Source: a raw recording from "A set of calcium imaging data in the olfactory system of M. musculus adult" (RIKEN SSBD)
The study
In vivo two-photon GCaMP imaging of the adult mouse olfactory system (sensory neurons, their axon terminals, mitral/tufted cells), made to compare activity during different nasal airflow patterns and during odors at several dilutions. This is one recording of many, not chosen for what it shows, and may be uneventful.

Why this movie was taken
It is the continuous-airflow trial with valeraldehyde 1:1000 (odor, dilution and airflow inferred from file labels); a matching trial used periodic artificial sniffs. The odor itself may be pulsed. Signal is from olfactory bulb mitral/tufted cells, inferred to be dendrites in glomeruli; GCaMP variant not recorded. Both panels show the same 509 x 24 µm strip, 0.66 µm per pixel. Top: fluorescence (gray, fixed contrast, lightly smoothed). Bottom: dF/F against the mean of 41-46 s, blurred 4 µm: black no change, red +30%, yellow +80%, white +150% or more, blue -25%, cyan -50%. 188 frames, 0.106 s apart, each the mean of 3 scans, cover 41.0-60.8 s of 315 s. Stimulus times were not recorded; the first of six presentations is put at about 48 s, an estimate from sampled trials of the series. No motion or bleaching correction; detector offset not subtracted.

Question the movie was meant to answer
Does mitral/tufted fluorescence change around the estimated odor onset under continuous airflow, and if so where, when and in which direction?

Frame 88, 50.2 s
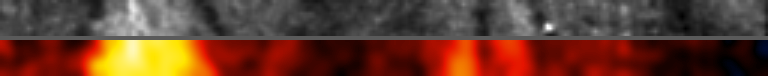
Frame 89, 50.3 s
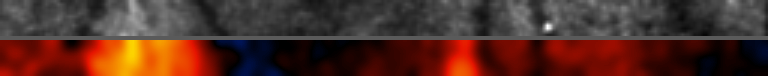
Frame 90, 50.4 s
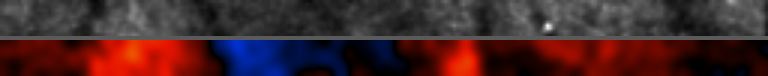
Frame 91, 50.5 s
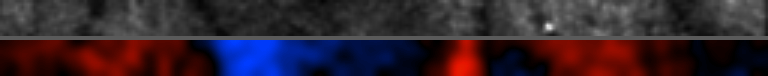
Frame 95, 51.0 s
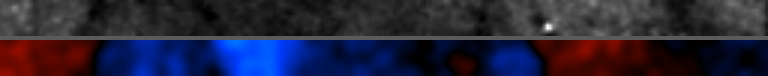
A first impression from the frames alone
Two glomerular domains appear to lose excitation together at about 50.0 s, so the 'deepening' suppression may only be GCaMP decay uncovering a floor already reached. Noted values across the inner gap are about +85% at 50.0 s, +16% at 50.2 s, about -2% at 50.3 s, -12% at 50.4 s, -20% at 50.5 s and -26% at 51.0 s. A single exponential from +85% to a -26% floor, with the 140 ms half-decay cited in the notes, gives about +13, -3, -12, -18 and -25% at those frames. The strongest unit (+85, +50, +30, +10, about 0%) falls to its own floor near -12% by about 0.59 per frame on average, the same rate. Inference: both domains were probably cut off nearly together, with suppression or loss of tonic input at full strength from the start. This revises the notes' reading that input faded at different rates in these two domains and that suppression then grew. The GCaMP variant is unrecorded and the indicator is not strictly linear, so the match could be coincidence.

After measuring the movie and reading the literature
Odor response fades at similar rates, masking suppression
When the odor response ends, two neighbouring patches of the mouse olfactory bulb dim at about the same rate toward different below-normal levels, so the seemingly growing suppression may just be the calcium dye fading, but the movies cannot show that suppression was complete from the start.

What cannot be shown comes first: whether suppression was at full strength when the odor drive stopped. That needs the indicator's decay in this mouse, which is not recorded and which no event here is fast enough to bound.

What is seen: at the end of the odor response the brightest glomerular domain and its neighbour dim quickly and end below their starting brightness. The neighbour passes +75, +41, +16, -2, -13, -21, -24, -27 and -28% from frame 86 to frame 94. Fits with free floors give 0.246 s (brightest) and 0.204 s (neighbour), floors -16% and -28%. Real baseline noise makes the two rates inseparable. In the matching periodic-airflow trial they are 0.249 and 0.251 s. The shared rate therefore holds in 2 of 2 events, in one field. A third domain agrees in the continuous trial (0.241 s); its periodic fit is poor.

Several measurements go against the reading. A fourth domain falls almost twice as slowly (0.46 s); in the periodic trial it keeps responding to each airflow cycle, so residual drive is likely. With a shared rate, the brightest domain is cut off later than its neighbour in both events, by about 0.05 and 0.10 s, so 'together' means within about one frame. The neighbour's constant is shorter in every fitting window of the continuous trial. Two bands that were not excited rise 13-16% as the others fall.

Fading drive read through a faster indicator fits the continuous trial as well as a sudden stop: 0.14 s with a 0.16 s fade gives chi2 18.1 against 20.2. Growing inhibition after an abrupt stop fits jointly only if the indicator is at least about 0.22 s, with ramps up to about 0.2 s. A 0.3 s ramp injected into the neighbour's trace was often underestimated, so finding none proves little.

Each frame averages three scans and the color panel is blurred over 4 µm. This hides differences below about 0.1 s and may make cut-offs look more alike; the fits used the lightly smoothed gray panel and modelled the frame averaging. It would not create different floors. Only one presentation of six is excerpted. Motion and clipping do not explain the result.

The cited 140 ms half-decay matches a Thy1-GCaMP6f line in cortex, ±70 ms. Glutamate imaging elsewhere favours lost input as a common cause of such dips; here active inhibition and lost tonic input are not separated.

The correction is reasonable: growing suppression and different fading rates are not required for these two domains. It is an ordinary property of calcium imaging, and whether the source paper shows it is unknown.

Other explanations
1. Drive fades over 0.1-0.2 s with a faster indicator. For: joint A/B/E fits with tau 0.14 s and a 0.16 s fade give chi2 18.1, against 20.2 for the best step. Against: periodic fits prefer the step (37.8 against 49.8), though E dominates that misfit. About 25%.

2. Excitation stops abruptly and inhibition then grows. For: allowed in B alone, with tau 0.14 s and a 0.18 s ramp (chi2 8.9), and jointly at tau 0.22 s with ramps of 0.12-0.20 s. Against: with shared tau of 0.18 s or less it fits A, B and E badly (chi2 63 or more). Positive control: a 0.3 s ramp injected into B was recovered at a median 0.30 s (5-95%: 0.02-0.64) in the continuous trial and 0.14 s (0.01-0.33) in the periodic, so finding none in B (0.01 and 0.00 s) is weak evidence. About 20%, overlapping rival 1.

3. Really different rates in A and B in the continuous trial. For: 0.25 against 0.19-0.21 s along the strip. Against: within baseline noise, and absent in the periodic trial. About 15%.

4. Artefact. Motion, focus and clipping are unlikely. Out-of-focus light from A could lend B some of A's decay, and the 13-16% rise in L and R could include a shared background change; neither explains the opposite-signed B floor. About 5%.

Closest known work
Nearest: PMC8059884 (opened at passages): glutamate and calcium imaged together in M/T glomeruli. Suppressive calcium responses were nearly always accompanied by glutamate suppression, and dynamics were diverse. Same: below-baseline M/T signals explained by loss of input. Differs: no offset decay-to-floor analysis in the passages read. Left as new: only the numbers for these two events.
PMC6597857 (opened at passages): M/T GCaMP6f under artificial inhalation; suppression detected against baseline activity. Same kind of preparation; no decay argument in the passages read.
PMC4177405 (opened at passages): Thy1-GCaMP6f GP5.17 half-decay 140±70 ms in visual cortex, probably the source of the cited 140 ms. Different region and stimulus.
PMC8275716 (opened at passages): M/T calcium signals are slower and longer than spikes, the same caution in general form.
PMC9145232 (opened at passages): M/T coupling to odor pulses; nothing on this point in the passages read.

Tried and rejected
My first statement that cut-offs agree within about 0.03 s held only at one assumed tau (0.22 s, continuous trial); the joint fit gives spreads of 0.05 and 0.12 s with A after B, so it is withdrawn. Deconvolution with tau 0.10-0.24 s could not decide: 0.20-0.24 s makes drive drop near the floor in 2-3 frames, 0.10 s makes it fade over about 0.5 s. No event is fast enough to bound the indicator decay. Could not be run: single-scan traces, the other five presentations, a measured indicator decay, and glutamate imaging.

